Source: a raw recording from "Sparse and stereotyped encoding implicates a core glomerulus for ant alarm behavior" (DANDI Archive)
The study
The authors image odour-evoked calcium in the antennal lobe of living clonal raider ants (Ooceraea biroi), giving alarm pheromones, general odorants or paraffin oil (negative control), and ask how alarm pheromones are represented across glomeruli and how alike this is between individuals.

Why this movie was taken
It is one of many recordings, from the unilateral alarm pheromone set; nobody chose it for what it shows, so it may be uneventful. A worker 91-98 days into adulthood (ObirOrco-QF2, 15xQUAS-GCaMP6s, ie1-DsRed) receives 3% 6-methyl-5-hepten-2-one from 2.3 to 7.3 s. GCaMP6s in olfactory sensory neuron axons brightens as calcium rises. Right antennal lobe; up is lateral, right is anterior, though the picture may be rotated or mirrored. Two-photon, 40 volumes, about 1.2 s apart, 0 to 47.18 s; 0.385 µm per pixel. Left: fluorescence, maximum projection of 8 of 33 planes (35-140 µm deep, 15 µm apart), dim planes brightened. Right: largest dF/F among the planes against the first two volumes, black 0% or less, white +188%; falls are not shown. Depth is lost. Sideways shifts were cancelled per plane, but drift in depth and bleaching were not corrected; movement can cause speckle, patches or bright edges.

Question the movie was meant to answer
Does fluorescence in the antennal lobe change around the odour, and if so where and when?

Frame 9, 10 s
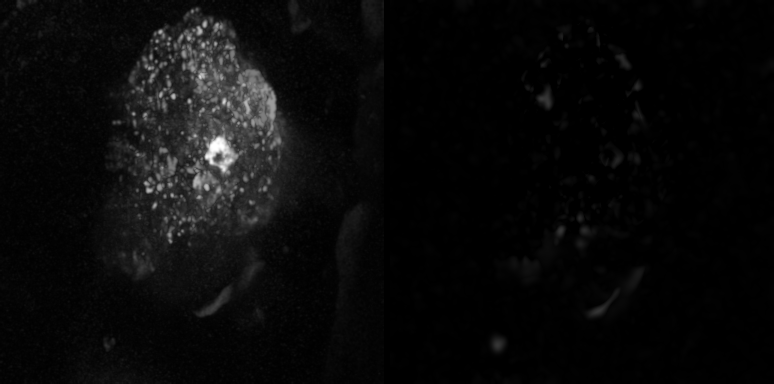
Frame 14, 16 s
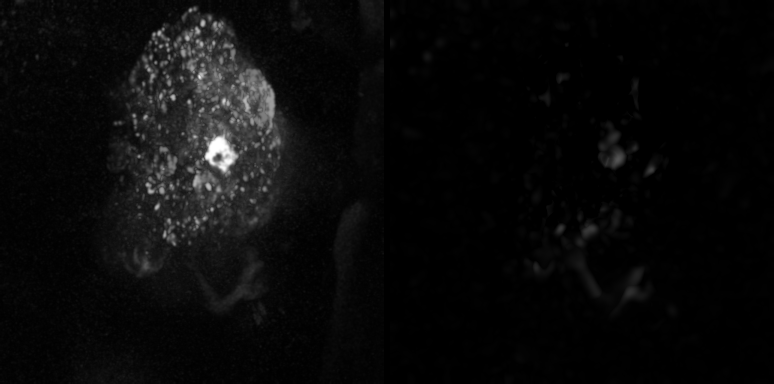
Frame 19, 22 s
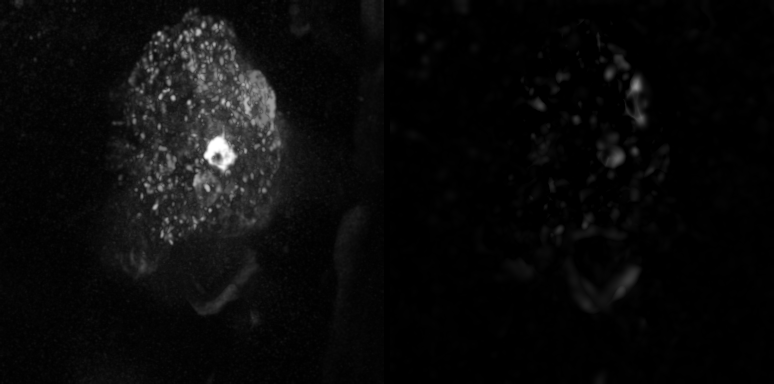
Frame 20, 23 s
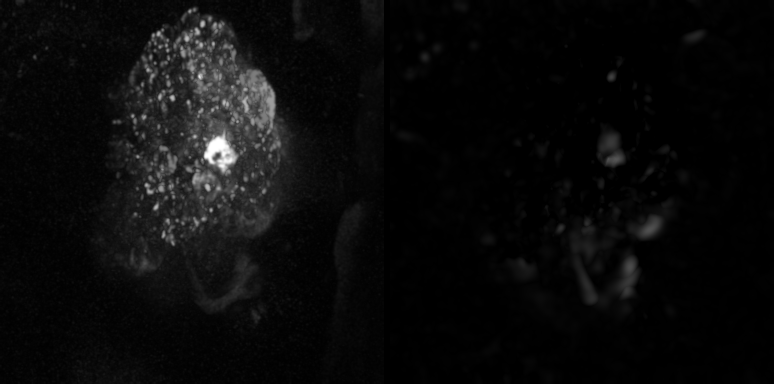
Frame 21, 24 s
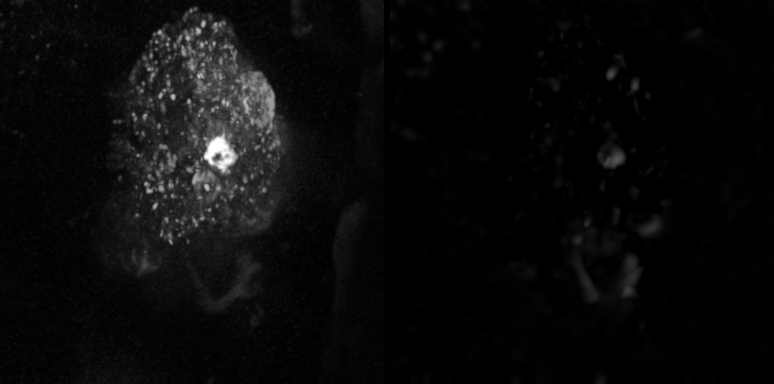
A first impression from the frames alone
The brightest neuropil rises only after the odour ends and stays high to the end. Seen: the ring's dF/F starts as a faint outline at 10 s, climbs to about 16 s, then stays near 40-50% in most readable volumes. The ring also becomes clearly brighter in fluorescence and remains so. Established: bleaching would dim it, and GCaMP6s decay alone would not last over 30 s. Inference: prolonged or post-odour calcium is possible, and so is a slow local depth shift. The notes cite a similar late rise with the ketone in this ant and in a second ant, but a fall with 4-methyl-3-heptanone, so a compound-specific after-response deserves a test.

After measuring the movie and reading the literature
A glomerulus brightens after the pheromone stops
After a 5-second puff of one alarm pheromone, one very bright spot in an ant's smell centre begins to glow more strongly at about the time the puff ends, and it stays brighter for the rest of the 47-second recording while the tissue around it slowly fades; both trials of this odour seen in this ant show it.

First, what could not be tested: the full 33 planes and oil trials were not available, and the order of trials is unknown.

One glomerulus in this ant is a very bright ring. During the puff it does nothing clear. At 8.5-9.7 s, just after the odour's recorded end at 7.3 s, it brightens, and it stays 30-40% up until 47 s apart from two movement volumes, while its surround loses about 10%. No patch of equal size elsewhere rises more than 5%. A blind scan for sustained rises finds only the ring or patches touching it in this movie, and only the ring in the second ketone trial of the same ant. So 2 of 2 ketone trials show it, and 0 of 1 heptanone trial. The first reader's description is right.

Could the projection have made it? Planes 15 um apart, taken at their maximum, can turn a small local depth shift into a brightness change. Clipping can only shrink the left-panel rise. Against a shift, texture next to the ring stays at 0.90-0.93, its outline and hole are kept, and real movement volumes lower it. For a shift, the neighbouring pale ring dims as the bright one brightens in both ketone trials (r -0.78 and -0.66), but not in heptanone, where both fall. Inhibition between glomeruli would look the same. This is the strongest evidence against my reading.

A second doubt is state. In the heptanone trial the ring starts unusually bright and soon declines, as if it had slow states of its own or were recovering from an earlier odour.

In other ants the support is weaker. One shows two neighbouring glomeruli lighting up at 9.7-12 s and staying up, among other rising patches; one drifts too much. Hexanol gives a late, long, decaying rise in an unmatched glomerulus, so slow time courses are not unique to the ketone.

Seen, then, is a local, late, lasting brightening. Calcium, odour cause, compound specificity and mechanism are inferred. An early glomerulus in the same movie is back at baseline by frame 17, so lingering odour would have to act on this ring selectively.

Off and prolonged responses in receptor axons are known in flies, and late peaks in carpenter ant projection neurons. What is left as new is more than 35 s in ant sensory axons after an alarm pheromone. It was not found in print, but the source paper could not be opened. Next: sum all planes, order trials by clock time, and compare oil trials.

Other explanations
1. Local depth shift or tilt, planes 15 um apart (about 15%). For: depth was not corrected; only 8 planes; the neighbouring pale ring dims in opposition, r -0.78 and -0.66. Against: texture next to the ring 0.90-0.93 and ring shape kept in both trials, similar onset in both, and whole-lobe movement volumes lower the ring in both.
2. Slow spontaneous or carry-over state of a tonically bright glomerulus (about 15%). For: in 2462 the ring starts bright (36% of core pixels clipped; ring/pale ratio 2.51 against 1.80 and 2.08) and soon declines. Against: onset at 8.5-12 s in 2 of 2 ketone trials; but two trials are few.
3. Air flow, valve or arousal (about 4%). Against: the heptanone trial with the same recorded timing shows no rise (n = 1). Oil was not testable.
4. Laser heating, bleaching or display scaling (about 1%). Bleaching goes the wrong way; contrast is fixed within a movie.

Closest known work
Nearest: PMC5960692 (opened, passages). Drosophila ORN axons in glomeruli, 10 s odours; off (median 44%) and prolonged (27%) time courses are common, and in most glomeruli positive responses return to baseline within 20 s. Same: post-odour calcium in sensory axons. Left as new: an ant, an alarm pheromone, and more than 35 s without decline.
PMC11265976 (opened, passages): same ant line and method; slower decline of 3-hexanone responses in PGb of old ants. Differs: the ketone studied here is not in its panel; no late-onset response in the passages read.
PMC2841603 (opened, passages): Camponotus fellah projection neurons; some responses peak after the stimulus, some have a prolonged tonic part. Differs: second-order neurons, seconds not tens of seconds.
PMC13066794 (opened, passages): persistent OFF responses in locust AL and mouse OB; says pure OFF responses are seldom seen in ORN input.
PMC13733831 (abstract and one search without match): spontaneous activity in developing ant OSNs; a lead for rival 2.
PMC9941220 (one passage search): the ant's alarm pheromone; no imaging passage found.

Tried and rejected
Sideways spreading or focus blur: growing disks give a similar rise, 61-73% in the main movie and 32-37% in 2660. Whole-lobe brightening: the surround falls. Movement: bad volumes are few and lower the ring in the left panel. Right-panel trace alone: noisy and lifted by movement. Firm inhibition before rebound: the dip is within noise. One shared onset time in all ketone movies: my matched disks gave 8.5-9.7 s, but the blind scan gave 8.5-12 s in the clear cases, so it was dropped. 15997083 as a clean replicate: texture falls to 0.3-0.5. A rise unique to the ketone: the scan also lists sustained patches in hexanol and two in heptanone, most with unstable baselines or late onset. The first automatic peak search, which found mostly threads at the lobe edge, was replaced.

